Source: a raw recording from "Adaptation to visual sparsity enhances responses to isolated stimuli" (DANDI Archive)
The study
The authors image genetically targeted motion-vision neurons in the optic lobe of living, head-fixed Drosophila while the fly views light and dark patterns. They ask whether and how responses depend on stimulus sparsity, that is, whether contrast changes are rare and isolated or dense. The optic lobe has repeating columns serving neighbouring points of the visual field, with ON (brightening) and OFF (darkening) pathways.

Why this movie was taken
It is one of many recordings across cell types and flies, not chosen for what it shows. Mi1 neurons (ON-pathway medulla cells) of a 2-7-day-old female express GCaMP6f (genotype +;UASGC6f;R19F01; brighter = more calcium). One two-photon plane. Top: fluorescence. Bottom: difference from each pixel's median in this clip (grey none, white brighter, black dimmer). One minute, starting 4.0 min into 8 min; 195 frames, each averaging 4 raw frames, about 0.31 s apart if the stated 13 frames/s is right (the file also gives 3). Background subtracted, smoothed, fixed contrast; no added motion or bleaching correction. Stimulus identity and times, scale and orientation are not recorded. Speckle is photon noise; paired black and white edges may be tissue motion; faint stripes may be stray stimulus light.

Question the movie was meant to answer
Does Mi1 calcium change during visual stimulation, and when, where and in which direction?

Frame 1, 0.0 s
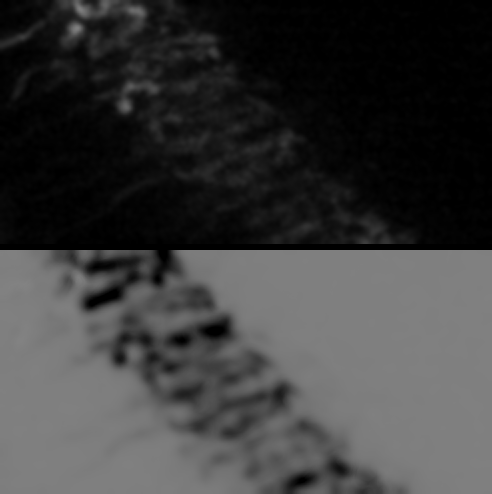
Mi1 neurons are columnar cells of the medulla, roughly one per column, so their array forms a map of visual space. From other work, photoreceptors drive the lamina cell L1, which responds to brightening by releasing less glutamate. Glutamate can inhibit through the chloride channel GluClα, so brightening is thought to relieve Mi1 of inhibition, depolarize it and let calcium enter; GABAergic inhibition contributes too, and Mi1's ON response survives loss of GluClα from Mi1 alone (PMC6845231). Mi1 then excites T4, the ON-direction-selective cell. GCaMP6f follows that calcium with a lag of tenths of a second. The experiment asks whether isolated and dense contrast changes engage these cells differently.

Here the Mi1 neurites form a diagonal band of roughly parallel strands, probably neighbouring columns cut lengthwise, with fine processes leaving one side. A few bright knots and loops may be varicosities or cells with more indicator or calcium; brightness alone cannot separate these.

The whole array is in a low-calcium state: strands along the band sit roughly two-thirds to three-quarters below their own median for the clip, with few paired bright edges, so tissue shift alone is an unlikely cause. The deficit looks deepest in a few strands because those are the brightest ones; in proportion it is similar along the band, so no column stands out. The light then falling on the eye is unknown, so darkness, adaptation or a pause between stimuli could each explain this quiet state.

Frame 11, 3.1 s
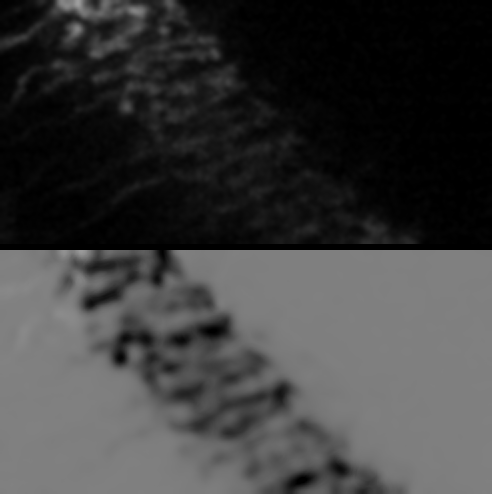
The Mi1 array stays quiet for about 2.5 s, with a slight drift downward, and then calcium probably begins to rise at one end of the band. Between 2.5 and 3.1 s the strands and knots at the brighter end light up together, along with fine processes leaving the band there and, more weakly, farther along. The middle and far end barely change. If this is a visual response, a brightening has probably reached the part of the visual field those columns serve, releasing them from L1's inhibition; a whole-field flash should have recruited more of the array.

The rise is only a start: most strands, even in the responding end, remain below their median, and only a small patch exceeds it. It also rests on the last frame. A small shift in focal depth could bring other neurites into view, and the hooked neurite nearby looks dimmer than at the start, so later frames must show whether the rise grows in the same strands.

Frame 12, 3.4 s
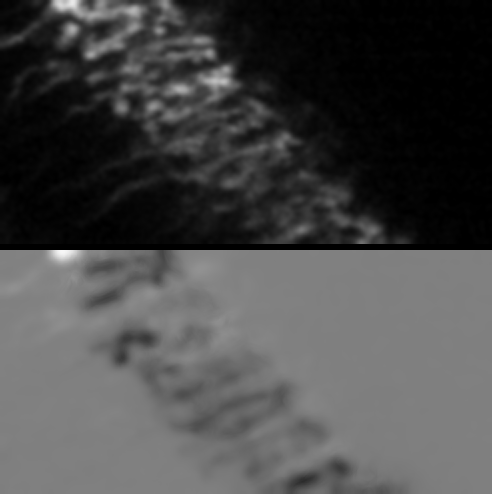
Mi1 calcium probably now rises across nearly the whole array. Within about 0.3 s, strands along the band brighten, including the middle and far end that were quiet at 3.1 s, and the deficit becomes shallower almost everywhere. Many columns changing nearly together point to a broad brightening or a dense pattern releasing them all from L1's inhibition. The last note's inference of a stimulus limited to one end now looks too narrow, though that end did lead by one frame.

Most strands remain at or below their median, and only one end patch clearly exceeds it, so the array is returning toward its usual level from an unusually low start.

Tissue movement probably contributes: a knot and its neighbours shift slightly sideways, strands look sharper, and some fine processes outside the band dim or barely change. Refocusing could therefore mimic part of the rise; a sustained rise with stable positions would favour calcium.

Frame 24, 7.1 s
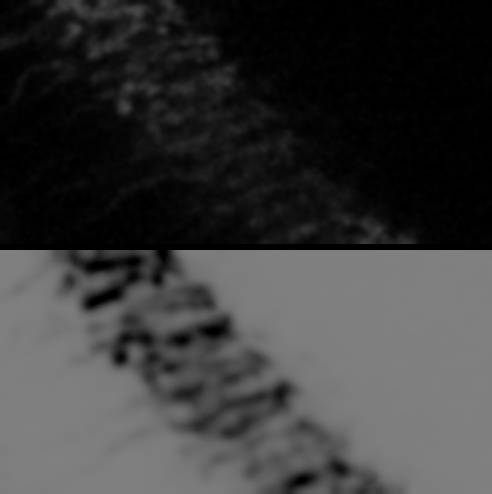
Mi1 calcium peaks and then collapses across the array, making this a transient of roughly 1.5 s. By 4.0 s the strands in the end that led, and well into the middle, exceed their median, so the rise at 3.4 s was more than a return to the usual level. By 4.6 s that end is already below median while a small patch at the far end stays above it. This lag hints that activity travelled along the map of visual space, as a moving bright region might cause, but the middle responded unevenly.

The fall is steep until about 5.2 s, then flattens into a low plateau through 7.1 s. Renewed darkness probably let L1 glutamate inhibit Mi1 again while calcium was cleared; adaptation to steady light could also end the response. Strands and fine processes dim together nearly in place, so the tissue movement suspected earlier cannot explain most of it, although the hooked neurite is slightly displaced.

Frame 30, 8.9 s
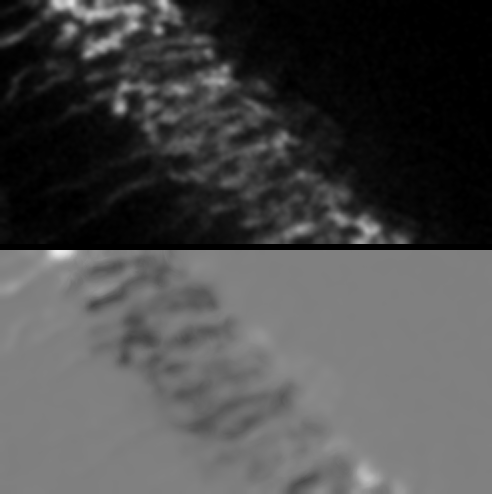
Mi1 calcium rises again across the array, about 5 s after the first rise began, then holds rather than collapsing. Strands begin to brighten by 7.7 s, most clearly at the end that led before, climb steeply until about 8.3 s and change little through 8.9 s. Renewed brightening has probably relieved the columns of L1's inhibition together, with calcium entry then roughly balancing clearance. Two rises suggest repeated stimulation, though spontaneous or state-dependent activity remains possible without stimulus times.

The response is uneven: patches at both ends exceed their median, while most middle strands recover only to somewhat below it. Weaker drive there or surround inhibition could explain this. Both ends are active by 8.0 s, so this rise gives little support to the earlier idea of activity travelling along the map.

The knot and its neighbours shift slightly, which may enhance signal at the band's outer margin, but strands and fine processes brighten together, favouring calcium.

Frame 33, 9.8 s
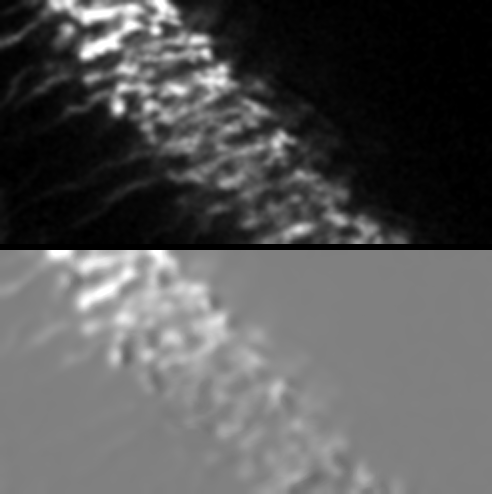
Mi1 calcium makes a second, larger step upward from the plateau at 8.9 s, so that hold was a pause and not a settled balance of entry and clearance. Both ends of the array cross their median first and together, by 9.2 s, while most strands between them are still at or below it. Middle strands follow by 9.5 s, and the leading half is still climbing at 9.8 s. A further brightening probably arrived before calcium from the last one had cleared, so the two responses summed.

The middle columns now exceed their median, so their weaker response at 8.9 s was not a fixed lack of drive.

The far end behaves differently: its brightest patch begins to dim after 9.5 s while the other end still rises. Columns seeing different contrast would explain this better than a uniform flash. In the first transient the far end outlasted the leading end, and here both ends start together, so no single direction of travel is supported.

Paired edges at the knot show a small sideways shift, but most strands brighten along their length without such pairs, favouring calcium.

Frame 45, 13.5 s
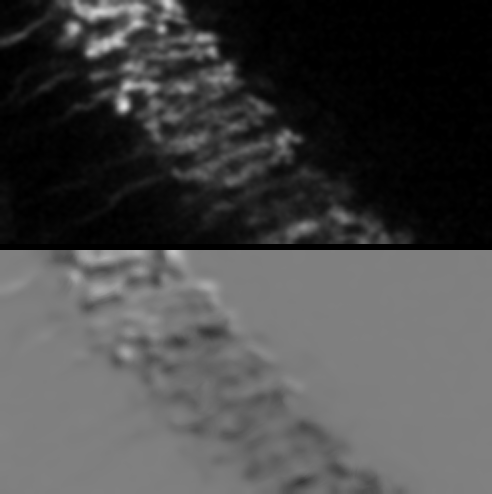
Mi1 calcium stays elevated but fluctuates for about 3 s, then falls sharply across the array. The peak at 9.8 s is brief: by 10.5 s most middle strands are back near their median, while both ends remain above it. A third rise then passes along the array from the far end: the far end strengthens by 11.4 s, the middle by 11.7 s as the far end slips back, and the leading end is strongest at 12.3 s while parts of the middle weaken. The far end brightens once more by 12.6 s. The steps are small, so this is only a weak hint of travel, but a bright feature crossing the mapped visual field would explain it better than a single uniform flash. Repeated brightening probably kept renewing calcium before it cleared.

Between 12.9 and 13.5 s that support ends, and the middle and far end drop below their median together. Darkening probably restored L1's inhibition widely, although stimulus offset or adaptation could contribute. Paired edges show sideways tissue movement, so the leading end's remaining signal is hard to judge. Elsewhere, broad dimming without matching bright edges favours falling calcium, though a focal shift may add to it.

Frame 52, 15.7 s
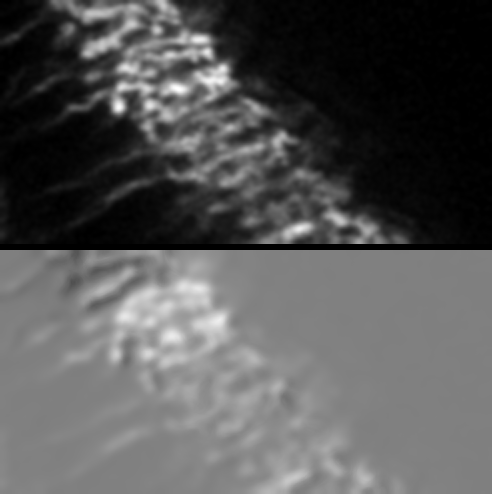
Mi1 calcium first keeps draining until about 14.8 s, then rises in sequence along the array. The far end brightens first, by 15.1 s, while the middle and leading end are still low. By 15.4 s the middle is above its median, yet the opposite end is near its lowest. At 15.7 s strands just inside that end jump from well below median to the strongest rise, while the outermost ones only recover.

Because the array maps visual space, a bright edge or region sweeping across the eye, releasing successive columns from L1's inhibition, would best explain this order. A single uniform flash would not, unless columns differed greatly in delay. This strengthens the earlier guess of travelling activity, but in the opposite direction to the first transient.

The far end and middle stay elevated behind the advancing rise, consistent with persisting light or slow GCaMP6f decay. Fine processes also brighten. Small shifts remain, but tissue movement would not readily produce this ordered advance.

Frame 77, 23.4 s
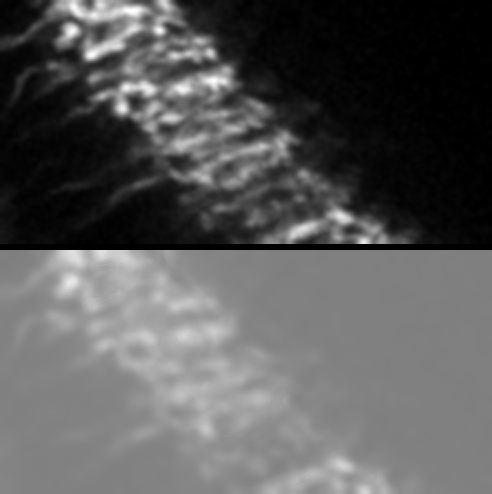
Mi1 calcium now travels along the array in repeated waves, all from the far to the leading end. The first completes by 16.0 s, when the outermost leading strands go from well below median to strongly above it. A second, the strongest so far, starts at the far end at 16.9 s, fills the middle by 17.2 s and peaks in the leading half at 17.5–17.8 s, near twice its median, while the far half fades. A third, weaker one passes the far end at 18.2 s, the middle at 18.5 s and the strands just inside the leading end at 18.8 s. Each of the first two crosses in roughly 0.6 s, and far-end rises come 1.2–1.8 s apart, so a drifting pattern or successive bars would explain this better than one edge.

A broader rise at 20.0 s coincides with a change in focus that brings the hooked neurite back, so its size is uncertain. Calcium then drains, with the leading end below median by 20.9 s and most of the array by 21.8 s. At 22.2 s the far end and middle recover first, the outermost leading strands by 22.5 s, and the leading half builds to 23.4 s.

Persisting focal shift probably exaggerates this last rise locally, especially near the knot; broad brightening along many strands still favours calcium.

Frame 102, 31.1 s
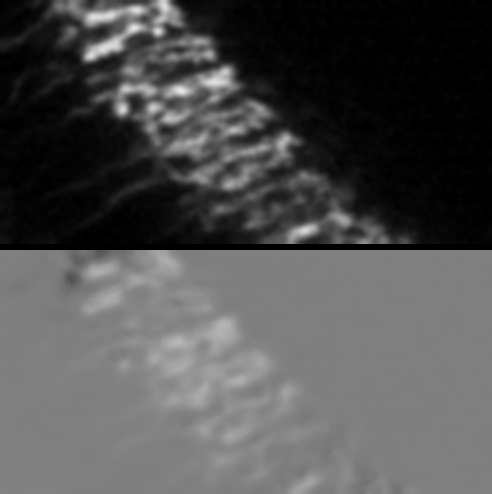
Mi1 calcium builds into the longest broad elevation so far, then collapses. By 24.0–24.6 s most strands are well above their median. After a slight sag at 24.9 s the signal climbs again to 26.5 s, when the weaker strands near the far end have joined, reaching about the same height as the wave peak at 17.5 s. The leading half dips at 26.8 s while the far end stays high, then recovers by 27.1 s, so contrast still differs between columns. Near-simultaneous recruitment suits sustained or repeated brightening over much of the mapped visual field, or motion across this row of columns instead of along it; a rise in behavioural state could also contribute.

Between 27.4 and 28.6 s most of this excess disappears, and by 29.8 s much of the leading half is slightly below median. Darkening probably restored L1's inhibition; adaptation is an alternative. By 31.1 s the middle columns rise again while the far end stays near median, suggesting a locally restricted brightening.

The knot and hooked neurite fade during the collapse while adjacent strands stay bright, so a focal shift probably exaggerates the fall at the leading end. The later rise in the middle, with the knot still dim, is better evidence for calcium.

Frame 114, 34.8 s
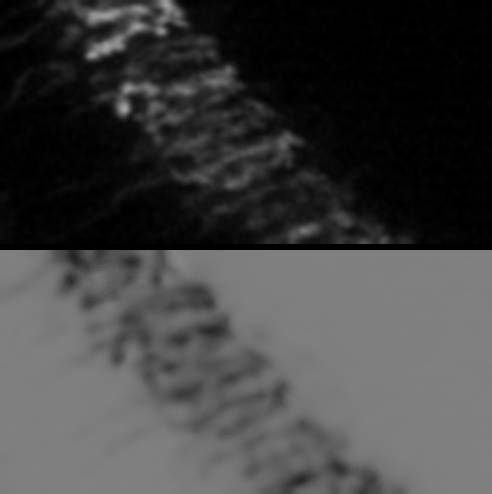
Mi1 calcium drains from the array in stages, with a brief partial recovery, then falls toward a low state. The response in the middle columns, new at 31.1 s, does not last: the far end slips below its median by 31.7 s. The leading end strengthens slightly at 32.3 s while strands just inside it dim, so these neighbouring columns probably see different contrast, or surround inhibition acts between them. At 32.6 s calcium drops abruptly along almost the whole array, the middle included, sparing mainly the outermost leading strands; a brief widespread darkening would explain this. A weak, broad rise brings most strands back near median at 33.5 s and fades by 34.2 s.

Between 34.2 and 34.8 s even the leading end falls, and nearly every strand lies at about half its median, lower than at any time since the rise at 15 s but not yet as low as at the clip's start. Widespread darkening probably restored L1's glutamatergic inhibition throughout the mapped field; stimulus offset is an alternative. The fall is fast, but plausible for GCaMP6f once calcium entry stops. Paired edges near the knot and the returning hooked neurite indicate slight movement, yet fine processes and strands dim together, favouring calcium loss.

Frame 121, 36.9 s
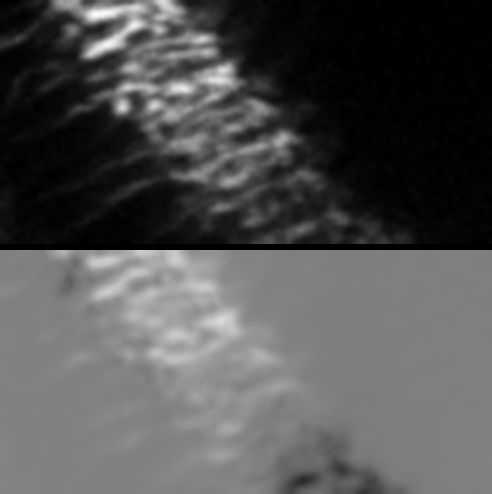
Mi1 calcium first drains close to the quiet levels seen before 3 s and near 7 s, though not quite as low, then rises in a fast wave along the array. The slow decline until 36.3 s, while the strands drift only slightly sideways, fits sustained L1 inhibition in darkness while residual calcium is cleared. At 36.6 s the leading end jumps from well below to far above its median, with the middle still low. By 36.9 s the middle has followed, the outermost leading strands are already fading, and most of the far end remains below median.

A bright edge or region crossing the eye, releasing successive columns from inhibition, best explains this order. It runs opposite to the sweeps between 15 and 19 s but at a similar pace, so the array probably responds to motion in either direction, as expected of a cell that is not direction-selective.

The outermost far end brightens briefly at 36.3 s, before the wave, perhaps from separate local contrast. Fine processes brighten too, some beside strands that are still quiet, so they may belong to other columns.

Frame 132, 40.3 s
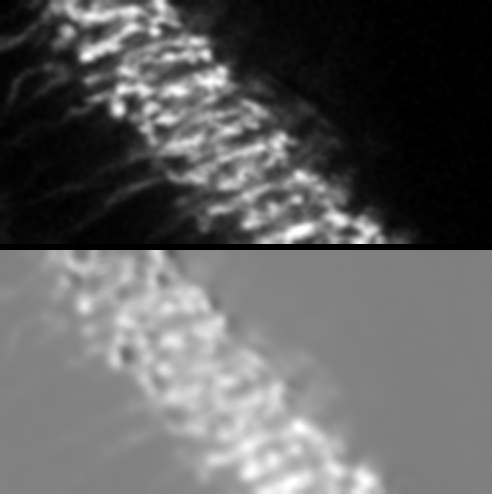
Mi1 calcium now travels along the array repeatedly in one direction, so the single bright edge suggested at 36.9 s looks too narrow. The first wave completes by 37.2 s, when the far end jumps from below to well above its median. A second follows at once: strands just inside the leading end peak at 37.5 s, and the middle and far end at 37.8 s while the leading end falls back. A third starts at the outermost leading strands at 38.2 s, is strong just inside them at 38.5 s, reaches the middle by 38.8 s, and lets the far end recover from a brief dip by 39.1 s as the rest fades. A fourth lights the leading end strongly at 39.7 s, then the middle by 40.0 s and the far end by 40.3 s.

Each region peaks at intervals of roughly 0.6–1.5 s, averaging near 1 s, so a repeating pattern, such as a drifting grating, probably alternately releases columns from L1's inhibition and restores it. Calcium clears enough between bright phases to keep the waves distinct, though this sampling could hide still faster cycles.

Paired edges at the knot and sharper strands show that tissue shifted after 38.2 s, but movement would not readily make opposite ends alternate in this order.

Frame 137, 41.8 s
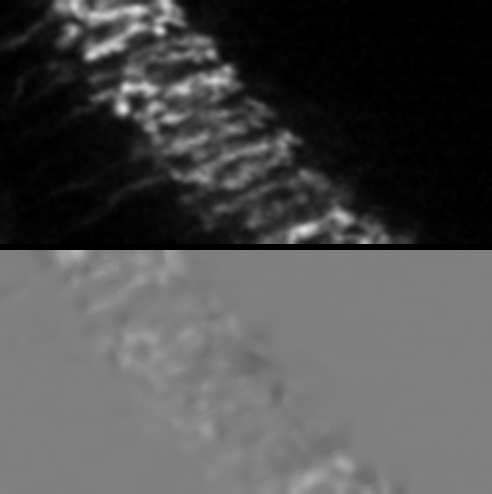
The Mi1 array carries one more wave in the same direction, then loses the elevated calcium on which it rode. At 40.6 s the leading end brightens again while the middle dims and the outermost far end is still finishing the previous response. The middle strengthens at 40.9 s as both ends weaken, and the far end recovers at 41.2 s, with a slight rise at the outermost leading strands that may be the start of another cycle. Each region repeats within about 0.6–0.9 s, at the short end of the intervals seen so far; this sampling barely resolves it. Dips are shallow, probably because calcium and slow GCaMP6f had too little time to recover.

From 41.2 to 41.8 s most strands return to near median, with modest signal left at the two ends. The drive has probably weakened or stopped, though adaptation could contribute. The knot shifts slightly and the outer margin darkens, so movement affects local detail, but broad dimming favours calcium clearance.

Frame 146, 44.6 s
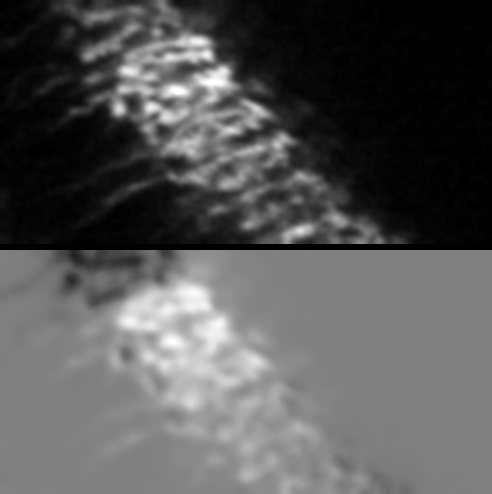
Mi1 calcium drains across the whole array, then returns as a wave running opposite to the recent series. Most strands fall below their median by 42.2–42.5 s and sink slowly until 43.7 s, so drive had stopped; sustained L1 inhibition in darkness while residual calcium clears would fit. At 44.0 s the far end alone jumps above its median, and by 44.3 s the whole far half is well above it while the other half stays low. At 44.6 s the middle and the strands just inside the leading end jump to the strongest signal, the far half is already fading, and the outermost leading strands remain below median.

This repeats the order seen in the sweeps between 15 and 19 s, strengthening the case for moving edges and for Mi1 responding to either direction. The outermost leading strands, already draining, fall faster at 44.0–44.3 s while the far end lights up, as they did at 15.1–15.4 s; surround inhibition or local darkening ahead of the bright region could cause this.

Paired edges at the knot show a sideways shift at that moment, but fine processes beside the middle brighten too, favouring calcium.

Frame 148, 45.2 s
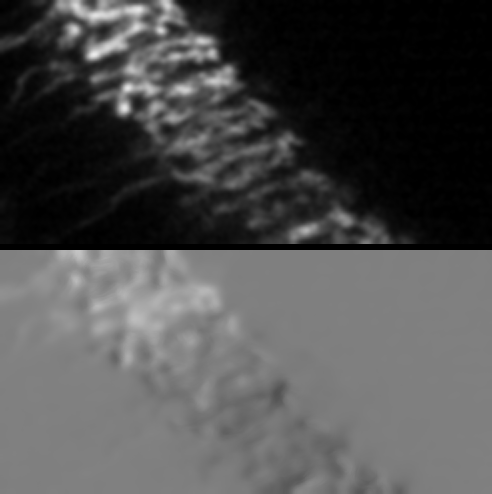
The Mi1 wave completes its run to the leading end, then fades along the array in roughly the order it arrived. At 44.9 s the outermost leading strands jump from well below to above median. Strands just inside stay strongest, while the middle weakens and the far half returns to about median. By 45.2 s the leading half keeps only a modest excess and most of the far half is below median.

The wave takes about 0.8 s from the outermost far end to the outermost leading strands, close to the roughly 0.6 s of the similarly directed sweeps near 15 and 17 s given frames 0.3 s apart, so the speed as well as the order may repeat. Signal also clears quickly behind it, which suits a brief bright phase, as from a moving bar or grating, with darkness restoring L1's inhibition; adaptation to lasting light is an alternative.

The band shifts slightly by 45.2 s, affecting local edges, but fine processes beside the leading end brighten with its strands, favouring calcium.

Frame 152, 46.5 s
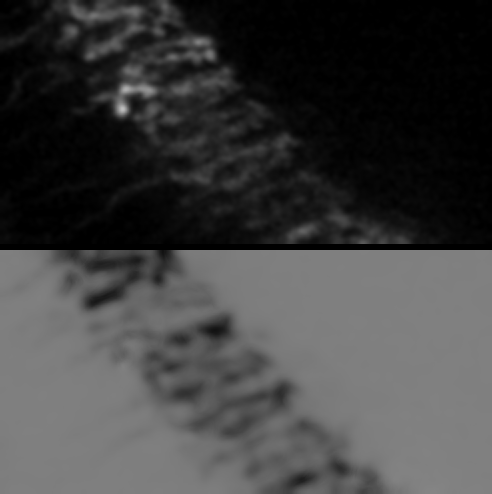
Mi1 calcium drains from the whole array without another wave. The outermost leading strands, the last to be recruited, fall from above to slightly below median by 45.5 s and well below by 45.8 s. Strands just inside are near median at 45.5 s and then sink too, staying less far below it. Both groups lose about three-quarters of their signal between 44.9 and 46.5 s, so the neighbours probably keep more because the wave filled them more, without needing a different inhibition. The far half and middle, recruited earlier, are already lower than the leading half at 45.5 s.

The middle and far half sink steadily, and the loss slows after 46.2 s, as expected when entry has stopped and remaining calcium is being cleared. Darkness restoring L1's inhibition fits best. The far half has had no new rise for about 2 s, longer than the earlier repeats, favouring an isolated edge or bar over a continuing grating.

The knot's paired edges show a small shift that fades by 46.5 s, yet strands and fine processes dim nearly in place, favouring calcium loss.

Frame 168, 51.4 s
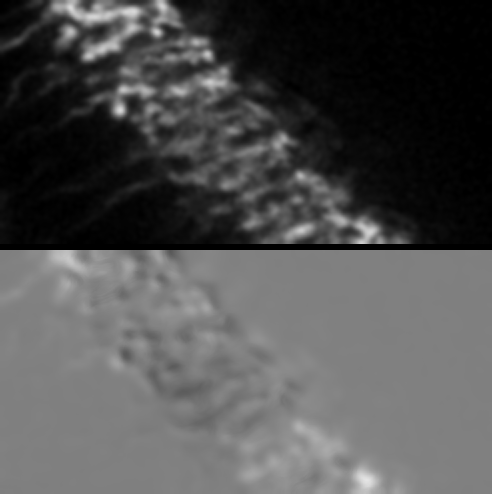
Mi1 calcium carries another wave toward the leading end, drains to a deep low, then recovers across the array. The outermost far end brightens alone at 46.8 s, the far half exceeds its median by 47.1 s, the middle reaches it by 47.4 s, and the outermost leading strands rise last, at 47.7 s. This crossing, about 0.7 s long, follows the one at 44 s by nearly 3 s, so slow or irregular repeats look likelier than an isolated edge.

A further response starts at the far end at 48.3 s and peaks there at 48.6 s, with only a weak rise reaching the middle; the leading end keeps sinking, so light probably reached only part of the mapped field. It fades from 48.9 s, and by 49.8 s nearly the whole array lies well below median, as expected if darkness prolongs L1's inhibition.

The leading margin and a fine process there brighten first, by 50.5 s; by 51.4 s most strands are near median and both ends above it. Broad or rapidly moving brightening could explain this. The knot's paired edges show a slight shift, but brightening throughout the band favours calcium.

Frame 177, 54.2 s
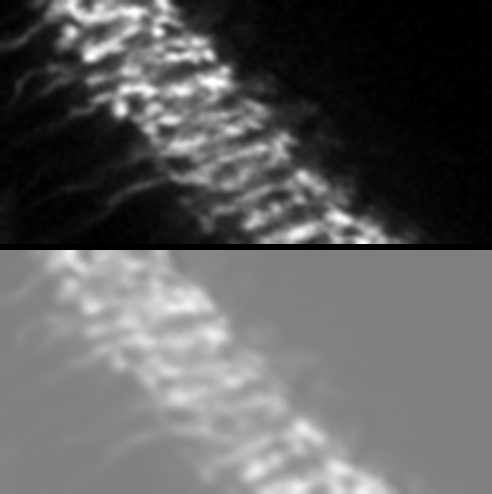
Mi1 calcium climbs in steps from partial recovery to one of the broadest elevations so far. It hesitates first: at 51.7 s the leading end and middle dip or stay below median while only the far end remains elevated. At 52.0 s nearly the whole array jumps above median within one frame, middle included, with the largest signal at the far end and just inside the leading end. It holds to 52.6 s, steps up at 52.9 s along almost every strand, holds through 53.5 s, and steps up again by 54.2 s.

This resembles the build-up at 23.4–27.1 s more than the travelling waves. Sustained or repeated brightening over much of the visual field, or motion across this row of columns instead of along it, probably keeps releasing columns from L1's inhibition, with each response adding to calcium not yet cleared. A rise in behavioural state could also contribute.

The hooked neurite and a small tuft beside the far half become visible, so a focal shift probably adds to the rise, but brightening throughout the band, including fine processes, favours calcium.

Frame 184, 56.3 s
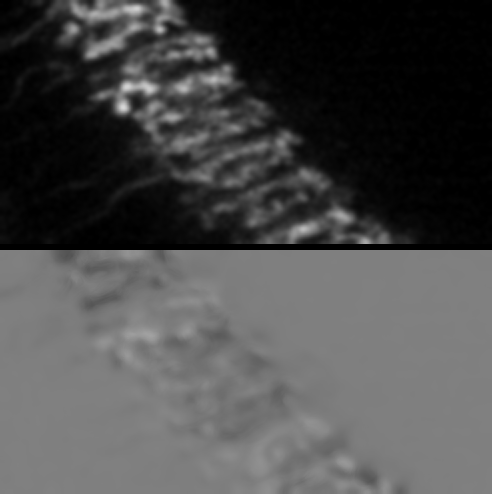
Mi1 calcium holds high, fluctuates around a peak and then collapses across the array. The broad elevation persists from 54.2 to 55.4 s with small dips at 54.5 and 55.1 s that involve nearly every strand, and is strongest at 55.4 s. Calcium entry was still matching or exceeding clearance, which favours sustained or repeated brightening over one brief flash; the alternation could reflect flicker close to the frame rate, or slight focal movement. The fall begins by 55.7 s in similar proportion along the whole band and removes most of the excess by 56.0 s, when the outermost leading strands are the first below median. By 56.3 s most strands are slightly below it, while parts of the far end stay slightly above.

Darkening or loss of the stimulus probably let L1's inhibition return nearly everywhere at once; the speed fits GCaMP6f decay once entry stops. The near-uniform fall argues against a single edge leaving along this row.

The knot shifts sideways and the tuft beside the far half fades, so movement or refocusing probably exaggerates the loss locally. Strands and fine processes dim together while the strands remain recognizable, favouring calcium.

